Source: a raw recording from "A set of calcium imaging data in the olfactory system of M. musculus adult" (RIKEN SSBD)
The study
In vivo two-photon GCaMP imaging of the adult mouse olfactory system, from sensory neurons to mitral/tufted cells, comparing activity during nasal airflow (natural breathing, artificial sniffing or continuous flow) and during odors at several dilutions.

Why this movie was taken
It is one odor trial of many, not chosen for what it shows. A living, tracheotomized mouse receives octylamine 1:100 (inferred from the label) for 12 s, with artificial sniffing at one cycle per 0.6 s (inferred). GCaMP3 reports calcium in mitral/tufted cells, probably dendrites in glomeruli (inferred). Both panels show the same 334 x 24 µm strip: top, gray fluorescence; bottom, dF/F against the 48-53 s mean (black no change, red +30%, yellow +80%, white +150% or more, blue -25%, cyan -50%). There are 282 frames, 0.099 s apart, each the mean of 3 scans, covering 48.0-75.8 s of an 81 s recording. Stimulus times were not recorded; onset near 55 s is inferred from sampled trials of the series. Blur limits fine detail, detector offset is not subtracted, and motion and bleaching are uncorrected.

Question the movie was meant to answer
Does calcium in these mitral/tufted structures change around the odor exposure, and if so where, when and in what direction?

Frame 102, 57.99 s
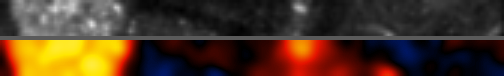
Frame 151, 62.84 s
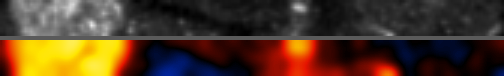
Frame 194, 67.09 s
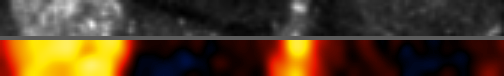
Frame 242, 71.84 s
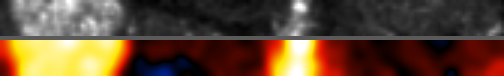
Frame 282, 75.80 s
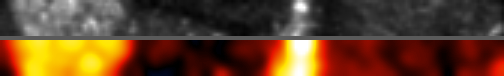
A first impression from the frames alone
A glomerulus barely responsive to the odor switches on at the probable odor offset and keeps sniffing rhythm. Seen: the territory changes from patchy around baseline at 67.09 s to raised across its width by 67.79 s, and stays raised to the end. Notes measure +3 to +16% within about 0.3 s, then swings around +10%, with the rise repeated in other trials. Established: offset responses are known but uncommon. Inference: it could be rebound from inhibition, receptors preferring thinning odor, or a changed airflow state. Persistence for more than 8 s is long for a simple rebound.

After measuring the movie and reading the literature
Sniff-driven bulb territory brightens when odor probably stops
In one patch of a mouse's olfactory bulb that already pulsed with each artificial sniff, the signal rose by about a tenth near the probable end of an odor and stayed raised for about eight seconds in four of four trials, but why it rose was not tested.

What this movie cannot settle comes first: no blank, different-duration or weaker-odor trial is available, and valve times were not recorded. The rise is seen; its cause is untested.

Mitral and tufted cells in olfactory bulb glomeruli often follow the airflow of each sniff even without odor. The first reader saw a dim territory, about 100 µm wide, turn on when octylamine probably ended. The rise is real in 4 of 4 trials: +11.4% here and +10.4, +11.4 and +9.3% in the others, against at most 3.5% in same-shaped windows elsewhere. Nearly all its pixels take part. From 67.8 to 75.6 s, 51 of 52 sniff-cycle means lie above the highest baseline cycle of their trial. The recording excerpt ends before decay.

An artefact is unlikely. The neighbouring strip stays almost flat. Measured sideways movement predicts at most a 0.25% change at the step, against 16-31% in the gray panel. Depth change was not directly measured. Averaging three scans and blurring cannot make an 8 s rise.

The description needs correcting. The territory already pulses before odor, opposite in phase to the left glomerulus. Odor is not without effect: an early dip of 3-4% in 4 of 4, though trial 28 moves then, and weaker pulsing. The stripe and left glomerulus also change around the probable offset. The 0.3 s rise belongs to this movie; smoothed over a sniff, the trials take 1.0-1.4 s.

The leading inference is release from odor-driven suppression with overshoot, about 45%. Printed work shows glomerular regions inhibited (11%) or responding at offset (2%) and inhibited neurons that overshoot (PMC3578271). But three results count against it: the mean dip has mostly faded before offset in 3 of 4 trials, pulsing does not jump back at offset, and the rise exceeds the dip and lasts long. Lingering octylamine at a lower, exciting concentration is therefore a serious rival, about 33%, since the other structures stay active and concentration-dependent switching is known. An airflow change at the valve is less likely, about 12%: onset and offset effects are unequal and pulsing is not larger than before. Sniff bursts, which mimic offset responses in awake mice, are excluded by the constant frequency.

A possible phase advance is not claimed. The probable source paper (Iwata 2017, cited) could not be read. What is left as new is small: one territory, one odor, a repeatable plateau of about 8 s carrying the sniff rhythm. It is a new case of a known kind.

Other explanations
1. Excitation by lingering, thinning octylamine, alone or added to release. About 33%. For: about 8 s persistence; left glomerulus and stripe stay high; onset of the rise overlaps in time with the stripe's; suppression or excitation depending on concentration is in print. Against: the territory reaches half-rise at 67.3-67.6 s, the stripe only at 68.3-68.9 s, which is weak evidence since structures may differ. Untested.

2. Airflow, pressure or humidity change at valve switching. About 12%. For: the territory follows sniffs without odor. Against: onset -3 to -4% and offset +9 to +12% are not mirror images; frequency is constant and ripple is not larger than before odor in 3 of 4, and equal in one. Untested without blanks.

3. Motion, focus, blood flow or stray light. About 5%. x,y motion rejected in 4 of 4. Depth shift, not directly measurable, is unlikely: neighbour flat, image pattern kept. Stray light from the stripe should follow its slower rise and fade with distance; the step reaches the far edge.

4. Late onset response or fixed-time event. About 5%. Untestable with one duration.

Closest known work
NEAREST: PMC3578271 (opened), mouse juxtaglomerular neurons, in vivo two-photon. Same: OFF responses shown with varied durations; of 91 responding glomerular regions 11% INHIBITED and 2% OFF; inhibited cells resume quickly and 4 of 7 overshoot. Differs: synthetic dye in mixed cells and neuropil, about 2 s odor, OFF transient. Left as new: only that one mitral/tufted territory, under artificial sniffing, shows an about 8 s raised plateau carrying the sniff ripple.
PMC8127944 (opened): mitral/tufted glomeruli; window extended 1 s for possible rebound; plateau not shown.
PMC8059884 (opened): glutamate onto mitral/tufted dendrites; increases returning slowly after offset, rare suppression; no offset rise in passages read.
PMC11908152 (opened): mitral/tufted glomeruli excited or suppressed by concentration; no offset passage found.
PMC3610170 (opened): apparent offset responses from sniff bursts when awake; excluded here by constant frequency.
PMC6597857 (opened): artificial inhalation, suppression; no offset match.
PMC7378796, PMC13116878 (opened): sniff-locked and airflow-driven basal activity; cite Iwata 2017.
PMC4219419, PMC7335155 (opened): no relevant offset passage found.

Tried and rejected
Measurements against my reading: mean suppression largely gone before offset in 3 of 4; ripple does not step back at offset; dip in trial 28 coincides with 1.7-3 px movement; one plateau cycle of 52 (trial 30) below baseline maximum; core of trial 30 above maximum in only 11 of 13; step maps agree unevenly between trials (r 0.13-0.77); rise in trial 26 starts gradually.
Withdrawn: 'complete in 0.3-0.6 s' holds for movie 27 at most, not the set; 'raised 7-13% throughout' is wrong, since trial 30 averages +4.6% at 71-73.5 s.
Phase advance of 47-65 degrees on a fixed 0.6 s clock, 4 of 4: not claimed. Clock error (fits 1.663-1.680 Hz) and a 17-46 degree advance in the left glomerulus leave its size undetermined.
Offset time following sniff phase: three of four in order, one not; not claimed.
Local odor-excited process at x about 385: not the cause; core without it steps +12.0, +10.3, +12.1, +8.9%.
Data handling: each frame averages 3 scans and is blurred over 4 µm. This can blur timing and borders (about 0.1 s and a few µm) but cannot create a rise over 100 µm for 8 s; the gray panel shows it too. dF/F without offset subtraction misstates size. The excerpt ends at 75.8 s, so the decay is unseen. Bleaching acts in the opposite direction.

